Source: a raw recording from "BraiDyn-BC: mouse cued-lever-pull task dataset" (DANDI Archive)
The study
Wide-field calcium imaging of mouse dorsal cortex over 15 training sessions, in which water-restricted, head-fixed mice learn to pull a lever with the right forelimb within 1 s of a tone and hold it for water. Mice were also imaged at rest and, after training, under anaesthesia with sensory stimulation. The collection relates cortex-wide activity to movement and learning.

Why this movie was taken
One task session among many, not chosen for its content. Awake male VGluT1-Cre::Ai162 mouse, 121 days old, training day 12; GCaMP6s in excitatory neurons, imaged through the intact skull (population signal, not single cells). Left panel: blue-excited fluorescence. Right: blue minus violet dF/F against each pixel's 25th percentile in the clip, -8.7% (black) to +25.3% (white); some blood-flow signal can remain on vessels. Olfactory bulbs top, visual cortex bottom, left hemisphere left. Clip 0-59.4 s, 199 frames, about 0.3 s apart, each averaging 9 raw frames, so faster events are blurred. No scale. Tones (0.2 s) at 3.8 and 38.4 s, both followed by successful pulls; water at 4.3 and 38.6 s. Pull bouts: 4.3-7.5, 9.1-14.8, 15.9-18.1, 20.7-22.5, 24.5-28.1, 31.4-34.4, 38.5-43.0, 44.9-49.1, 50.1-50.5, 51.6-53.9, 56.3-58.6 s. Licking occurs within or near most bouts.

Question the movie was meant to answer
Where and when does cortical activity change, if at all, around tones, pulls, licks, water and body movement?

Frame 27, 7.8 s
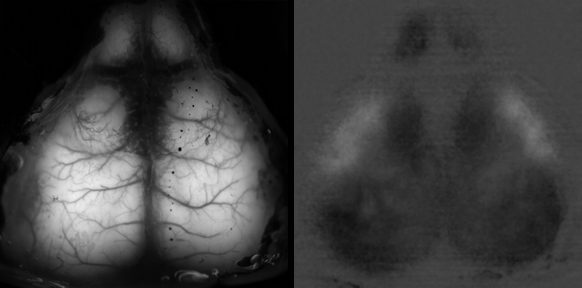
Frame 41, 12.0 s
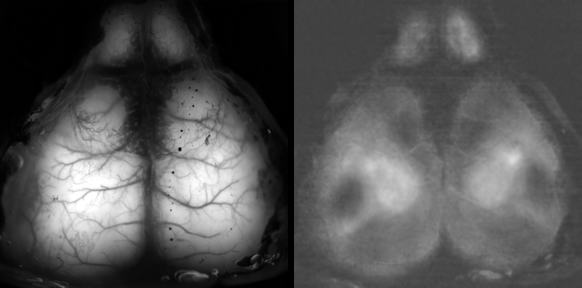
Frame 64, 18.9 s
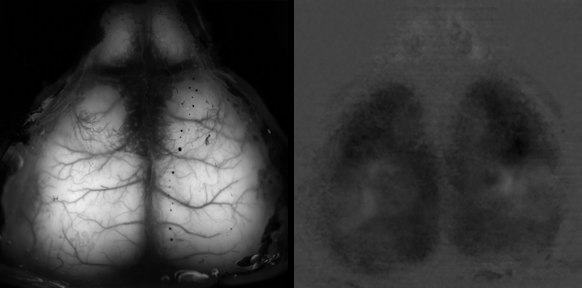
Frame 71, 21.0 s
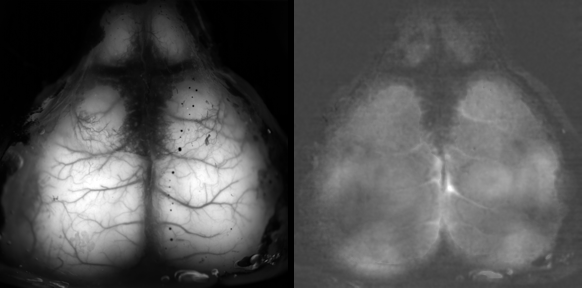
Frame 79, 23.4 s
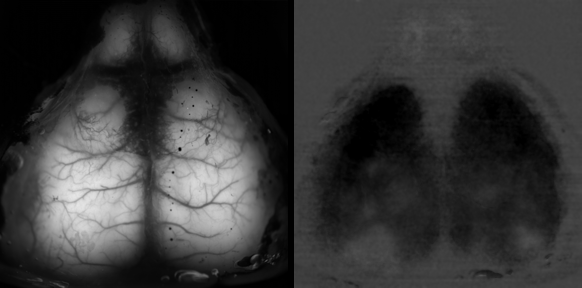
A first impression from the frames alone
Anterolateral strips and visual cortex behave as opposed networks. Frames show: whenever the anterolateral strips are clearest, visual cortex is low or falling. At 7.8 s the strips remain while posterior cortex is low. At 13.5 s they peak while visual cortex is the darkest cortex. At 44.1 and 54.3 s they persist beside deeply low visual cortex, and at 47.4-48.0 s they are active while lateral visual cortex is dim. Conversely, visual cortex is strong at 30.3-30.6 s when anterolateral cortex is deeply low, and visual patches outlast it at 23.4 and 35.1 s. The notes treat the strips and visual cortex separately. Established: orofacial-motor and visual cortex are far apart, so a shared vessel or local blur is unlikely to link them. Inference: a state such as swallowing, jaw movement or postural holding may excite anterolateral cortex while visual cortex is inhibited or loses arousal or eye-movement drive. It is not strict: both are up during global activation (4.2, 31.2 s) and both low at 23.7 s.

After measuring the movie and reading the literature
Frontal strips and visual cortex: not true opposites
In this one-minute clip the front-side motor strips and the visual cortex mostly brighten and dim together (visual cortex was low or falling at only 7 of 14 strip peaks, no more than chance); they look opposed in a few moments, or after the activity shared by the whole cortex is subtracted, which by itself makes front and back look partly opposed.

The tests that would settle this (pupil, jaw or throat recordings, the true violet channel, whole sessions) could not be run, and the blood-flow test that could be approximated came out against the claim: rebuilt violet shows the same contrast (-0.77).

The reader proposed that anterolateral strips and visual cortex are opposed networks. The quoted frames are accurate: at 13.5 s the strips are at +18% and visual cortex at -0.2%; at 30.6 s it is -7% against +11%.

The rule drawn from them fails. Of 14 strip peaks, visual cortex was low or falling at 7, against 64% of all frames. The regions correlate at +0.47, and same-direction changes outnumber opposed ones 71 to 13. The quoted frames are a selected minority.

A relative contrast remains. After global-mean removal r is -0.70, robust to dropping episodes and moving regions. Subtracting a mean containing both regions pushes distant areas negative: tile-pair medians run from +0.77 to about -0.4, with no negative raw pair, and a time-shift null yields -0.37. The excess is genuine in this clip, with a partial of -0.36 given limb, M2 and barrel cortex.

In five other movies the global-removed value is always negative, but only three exceed both nulls, and the strip-specific partial is absent in all five. In mice 66 and 54 limb cortex is equally opposed to visual cortex. Not all evidence favours co-activation: at rest, changes correlate at -0.10 with 46 opposed against 29 matching frames, and raw correlation exceeds time shifts in only two of the five. In the main clip, pulls and licks go with relatively lower visual signal.

Could processing have made this? Global removal makes part of it. Violet subtraction is not required, since uncorrected blue gives -0.61, but blood flow is not excluded; rebuilt violet is partly arithmetic. Averaging to 0.3 s hides fast lags, and 60-s excerpts give few independent events. The per-pixel baseline shifts levels, not correlations.

My explanation (inferred) is a global movement-related signal with unequal recruitment: the strip follows pulls more than visual cortex does (0.68 against 0.39). Swallowing, posture, eye movement and inhibition are untested. The source passages read do not report it. Anterior-posterior anticorrelation after global regression is published, mainly under anaesthesia (PMC5648115), as are area-specific effects of movement (PMC5883328). I see an ordinary relative contrast, not opposed networks.

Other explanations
1. Reciprocal strip/visual networks (the reader's idea): about 12%. For: the evidence listed against the mathematical account. Against: 7 of 14 strip peaks meet the rule, below the 64% chance rate, and in no other movie is it clearly above chance (rest 13/17 vs 68%, day 3 11/18 vs 66%, mouse 116 5/10 vs 69%, 66 4/11 vs 63%, 54 6/8 vs 73%). No lead or lag in 6 of 6. Strip-specific partial in 1 of 6. In mice 66 and 54 limb cortex is as opposed to visual cortex (-0.89, -0.82) as the strip. Global-removed strip is unrelated to pulls (0.08, p 0.54) or licks (-0.04, p 0.73).
2. Blood-flow residue: about 15%, not excluded. Uncorrected blue shows the opposition (-0.61), and violet, rebuilt as blue minus corrected, gives -0.77 (other movies -0.11 to -0.82), formally meeting the reader's refutation test. The violet difference is inverted and follows the calcium one by 0.3-0.9 s in 5 of 6 movies (mouse 54 does not), as a vascular response would; but the rebuilt violet contains minus the corrected signal, so part of the inversion may be arithmetic.
3. Strip outlasting pulls: about 5%. Strip-minus-visual is positive at only 6 of 11 bout ends.
4. Motion, saturation or display: under 5%.

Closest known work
Nearest: PMC5648115 (opened, passages): wide-field GCaMP6 connectivity in mice after global-signal regression. Same: anterior somatomotor against posterior visual/parietal anticorrelation once the global mean is removed. Differs: reported strongly under ketamine/xylazine (0.4-4 Hz) and said not to be observed in awake mice; no task. Left as new: at most that a slower relative contrast (strongest numerically below 0.15 Hz) appears in awake mice, in 60-s clips.
PMC5883328 (opened, passages): voltage imaging; running depolarises limb sensorimotor cortex, hyperpolarises barrel cortex and LM, biphasic in V1. Same: motor and visual areas respond differently to movement. Differs: running, no strip.
PMC11209646 (opened, passages): pupil-linked signals positive across sensorimotor to visual cortex, slightly negative in lateral motor cortex. Differs: no task, no strip-visual correlation.
PMC8285666 (opened, passages): widespread task activity largely ascribed to movements, focal ALM activity remaining. Differs: delayed licking, left cortex.

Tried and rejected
Lag search (peak at 0 s in 6 of 6). Removal of vivid episodes and halves (unchanged). Region displacement (main unchanged). Bands: raw +0.32, +0.64, +0.44 and global-removed -0.77, -0.62, -0.66 for <0.15, 0.15-0.5, >0.5 Hz. Bout-onset and bout-end averages: difference inconsistent by bout. Not possible here: pupil, eye, jaw, throat or EMG tests, true violet channel, whole sessions.

